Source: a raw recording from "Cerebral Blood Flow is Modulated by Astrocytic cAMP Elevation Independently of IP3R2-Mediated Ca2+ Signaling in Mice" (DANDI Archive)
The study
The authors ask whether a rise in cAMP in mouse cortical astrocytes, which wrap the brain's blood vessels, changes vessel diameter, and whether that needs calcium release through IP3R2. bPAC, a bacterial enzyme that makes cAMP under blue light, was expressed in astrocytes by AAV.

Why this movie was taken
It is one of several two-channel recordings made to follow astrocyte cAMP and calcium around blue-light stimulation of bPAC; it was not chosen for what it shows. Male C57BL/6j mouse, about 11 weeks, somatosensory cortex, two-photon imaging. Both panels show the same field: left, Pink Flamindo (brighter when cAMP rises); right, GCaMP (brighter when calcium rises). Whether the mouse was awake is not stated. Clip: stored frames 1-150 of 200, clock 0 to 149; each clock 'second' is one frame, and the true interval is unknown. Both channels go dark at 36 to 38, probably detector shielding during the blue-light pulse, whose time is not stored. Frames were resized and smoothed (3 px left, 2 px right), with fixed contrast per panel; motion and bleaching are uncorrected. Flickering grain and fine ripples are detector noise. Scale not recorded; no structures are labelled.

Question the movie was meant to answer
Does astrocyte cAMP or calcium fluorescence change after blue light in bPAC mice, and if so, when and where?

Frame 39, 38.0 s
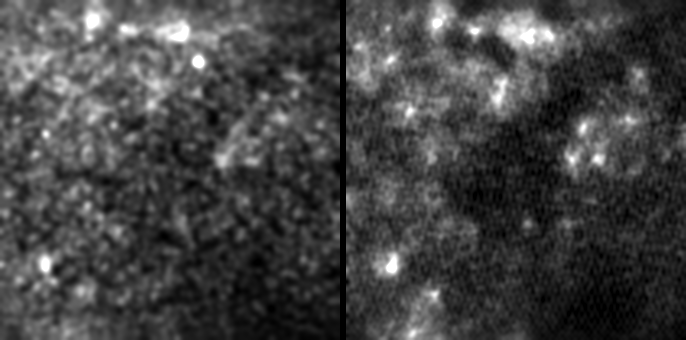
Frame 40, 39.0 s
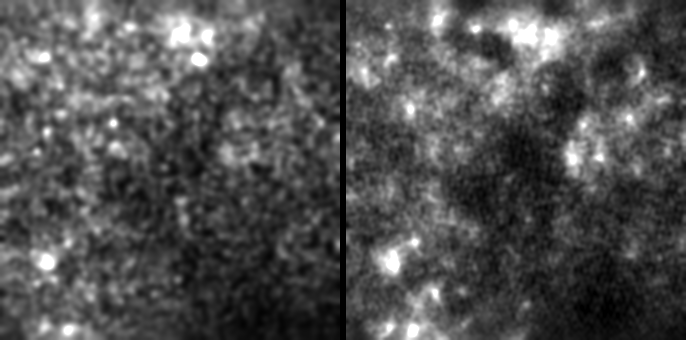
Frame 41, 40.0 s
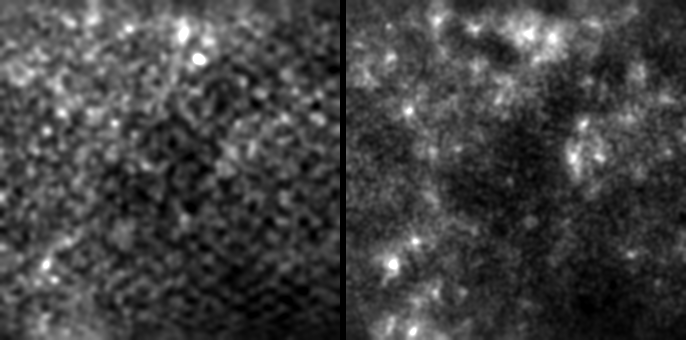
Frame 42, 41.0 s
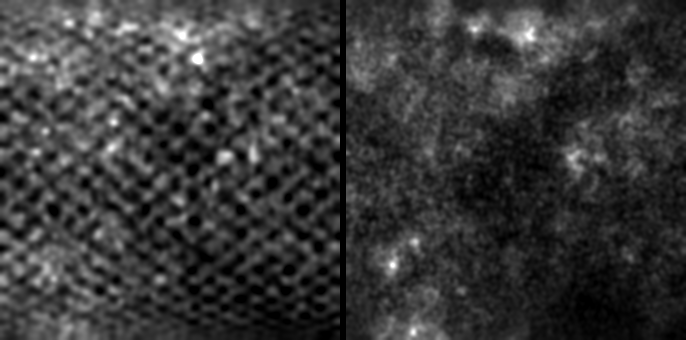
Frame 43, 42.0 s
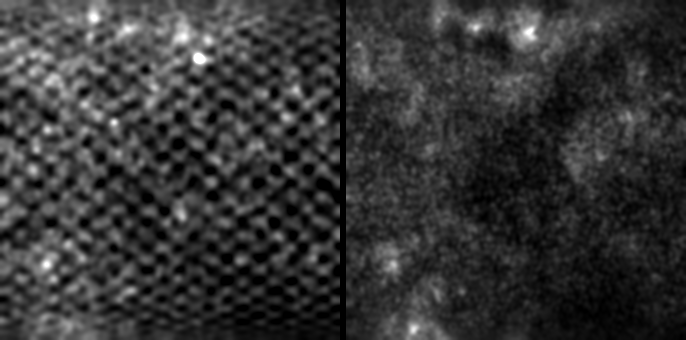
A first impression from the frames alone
Brief tissue-wide calcium rise right after the presumed pulse, with staggered onset but no travelling front. Frames: mean GCaMP is about 1.8 times baseline in the first visible frame, 2.4 in the next, and near rest about five frames after the gap. Upper and left tissue lead; lower and right tissue catch up one frame later. Knowledge: bPAC makes cAMP, and Gs-type signalling can raise astrocyte calcium, partly through released ATP. Inference: a trigger shared by many cells with different local latencies, rather than one cell igniting its neighbours. The calcium also ends quickly, although bPAC activity should decay over seconds to tens of seconds, so the calcium may follow the onset of cAMP rather than its level. The true frame interval is unknown, and arousal by the light is not excluded.

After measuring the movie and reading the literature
Brief astrocyte calcium burst after light, repeatably staggered
Right after the presumed blue-light pulse, astrocytes across the imaged patch of mouse cortex showed a short calcium burst in all five recordings, and in the one patch recorded three times some spots tended to rise earlier each time; a startle reaction to the light has not been ruled out as the cause.

The control that would settle the cause, GCaMP with the same light and no bPAC, is not among the movies. The cause is therefore untested, and so is any mechanism.

What is seen: when the detectors reopen, calcium signal rises over nearly the whole field. Net GCaMP is 1.77 times baseline in frame 39, 2.40 in frame 40 and at rest by frame 44, with a baseline scatter of 0.02. In frame 40, 97 of 100 blocks pass 5 SD; in the five frames before the pulse none did. The burst occurs in 5 of 5 two-photon bPAC movies, from 3 mice and 3 fields, peaking at 1.55 to 2.47. Shutter, motion, smoothing and repeated frames do not account for it.

The stagger is real but under one frame: 98 of 100 blocks peak together. Three recordings are of one field, and onset order repeats in 3 of 3 pairs, rho 0.60-0.79, above a null that keeps spatial correlation (0.30-0.38). Most checks weaken the local reading. Removing a smooth trend lowers it to 0.37, 0.65 and 0.32; removing amplitude and baseline too, to 0.31, 0.52 and 0.24. A left-to-right trend, missed by the first reader, means that 'no travelling front' is not secured. Another mouse shares that trend, with raw map correlations of 0.15-0.38 that vanish with a linear fit, so scan timing or uneven light may supply it. The dark gap and unknown averaging hide the true onset.

The trigger is inferred. A bPAC-driven rise is reasonable: the nearest opened paper, PMC4169180, found cyclase-dependent, ATP-mediated calcium after light on a Gs-type receptor in cultured astrocytes, and blue light alone gave no astrocyte rise in naive mice. Startle is a serious rival: control awake mice respond to such an LED, and air puff gives calcium without detectable cAMP.

The sharp cAMP-channel peak copies GCaMP with a slope of 0.13-0.15 in 5 of 5 movies, most simply bleed-through. Later, with GCaMP near rest, Pink Flamindo stays raised in 4 of 5 movies; the exception is the movie under study. That calcium follows cAMP onset rather than level has support in the replicates and none here.

The source paper could not be opened; its title and the record suggest that the average response is reported. What may be new is a partly repeatable onset order in one field of one mouse. It needs fast imaging and a bPAC-free control.

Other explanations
1) Startle or noradrenaline from the light, about 35%, alone or with bPAC. For: control awake mice responded to cortical LED light like opsin mice, which the authors attribute to seeing it; air puff gives large astrocyte calcium without detectable cAMP, resembling the main movie; later smaller tissue-wide events last a similar few frames, and four of four tested have amplitude maps correlated with the burst (rho 0.61-0.80), though shared GCaMP brightness predicts that. Against: the burst exceeds every later event severalfold and failed on none of 5 recordings. Wakefulness is not stated.
2) Direct light, heat or GCaMP photophysics, about 10%. Against: in 4 of 5 movies the peak comes one or more frames after reopening; naive-light negative.
3) Shutter or detector recovery, under 5%. Against: Pink Flamindo is already about at baseline in all rows in frame 39 while GCaMP climbs.
4) Motion or focus, under 5%. Against: small shifts and return to the same image; the -2.4 px fit in frame 39 is against me but is not seen in the other movies.
For the stagger only: 5) cell-to-cell wave, not excluded. 6) Scan timing, uneven light, or temporal averaging: likely contributor to the left-right part. Another mouse (rec_16130342) has the same gradient, and its latency map correlates 0.38, 0.15, 0.38 with the three recordings, falling to 0.14, -0.19, 0.06 once a linear trend is removed. 7) Clipping or fixed brightness pattern giving a repeatable bias: reduces but does not remove the agreement.

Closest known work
Nearest opened: PMC4169180 (passages): light on optoBeta2AR (Gs) in cultured astrocytes raises calcium, blocked by a cyclase inhibitor and mostly by apyrase or a P2Y1 blocker. Same: a cAMP-pathway light tool followed by calcium. Differs: culture, receptor not bPAC, responses highly variable on repeated stimulation. What is left as new: an in vivo burst in bPAC mice (probably in the source paper) and a partly repeatable onset order in one field.
PMC6981284 (opened, passages): noradrenaline axon stimulation or air puff, same cAMP probe in vivo; fast calcium, cAMP slow or undetectable. Differs: no bPAC.
PMC10487464 (opened, passages): Opto-alpha1AR calcium in vivo; LED startle in control awake mice.
PMC5290324 (opened, passages): blue light in naive mice, no astrocyte calcium rise.
PMC12554215 (opened, passages): red-light cyclase DdPAC in astrocytes; LTP persists without IP3R2; no calcium burst described in the passages read.
PMC5544736 (opened, passages): Pink Flamindo rises with bPAC in HeLa cells.
PMC13355343 (opened, passages): noradrenergic calcium driving cAMP, the opposite direction.
PMC10278990 (abstract only): locomotion calcium starts in distal processes and moves to the soma, a known source of ordered local delays.

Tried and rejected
Shutter by row profile: rejected. Motion by registration: rejected as main cause. First latency maps were spoiled by weak-signal blocks (-16 and -68 frames); redone above 8 SD. One script failed on syntax. The simple shuffled bound of 0.18 ignored spatial correlation; replaced by toroidal shifts and flips, whose largest values reach 0.49-0.70. Those nulls apply to raw values only; the trend-removed values have no matched null. Cross-mouse latency after cubic removal, used as comparison: -0.22 to 0.28 over seven pairs. Raster-axis test inconclusive (1.07 against 0.90). Late events too weak to compare onset order: left-right lag has mixed sign, and the event entered for rec_16130344 is noise. Bleed-through subtraction depends on an assumed factor of 0.133 and is not relied on. One-photon control: 7% light leak, then slow decline, no calcium channel.
Could processing produce it? Smoothing (2-3 px) and resizing cannot create a time-locked burst. Fixed contrast clips the brightest pixels, so peak values are slightly low. Unknown frame averaging and the dark gap hide the true onset and could turn amplitude or decay differences into apparent latency. The clip shows 150 of 200 frames; the missing 50 come after the burst.

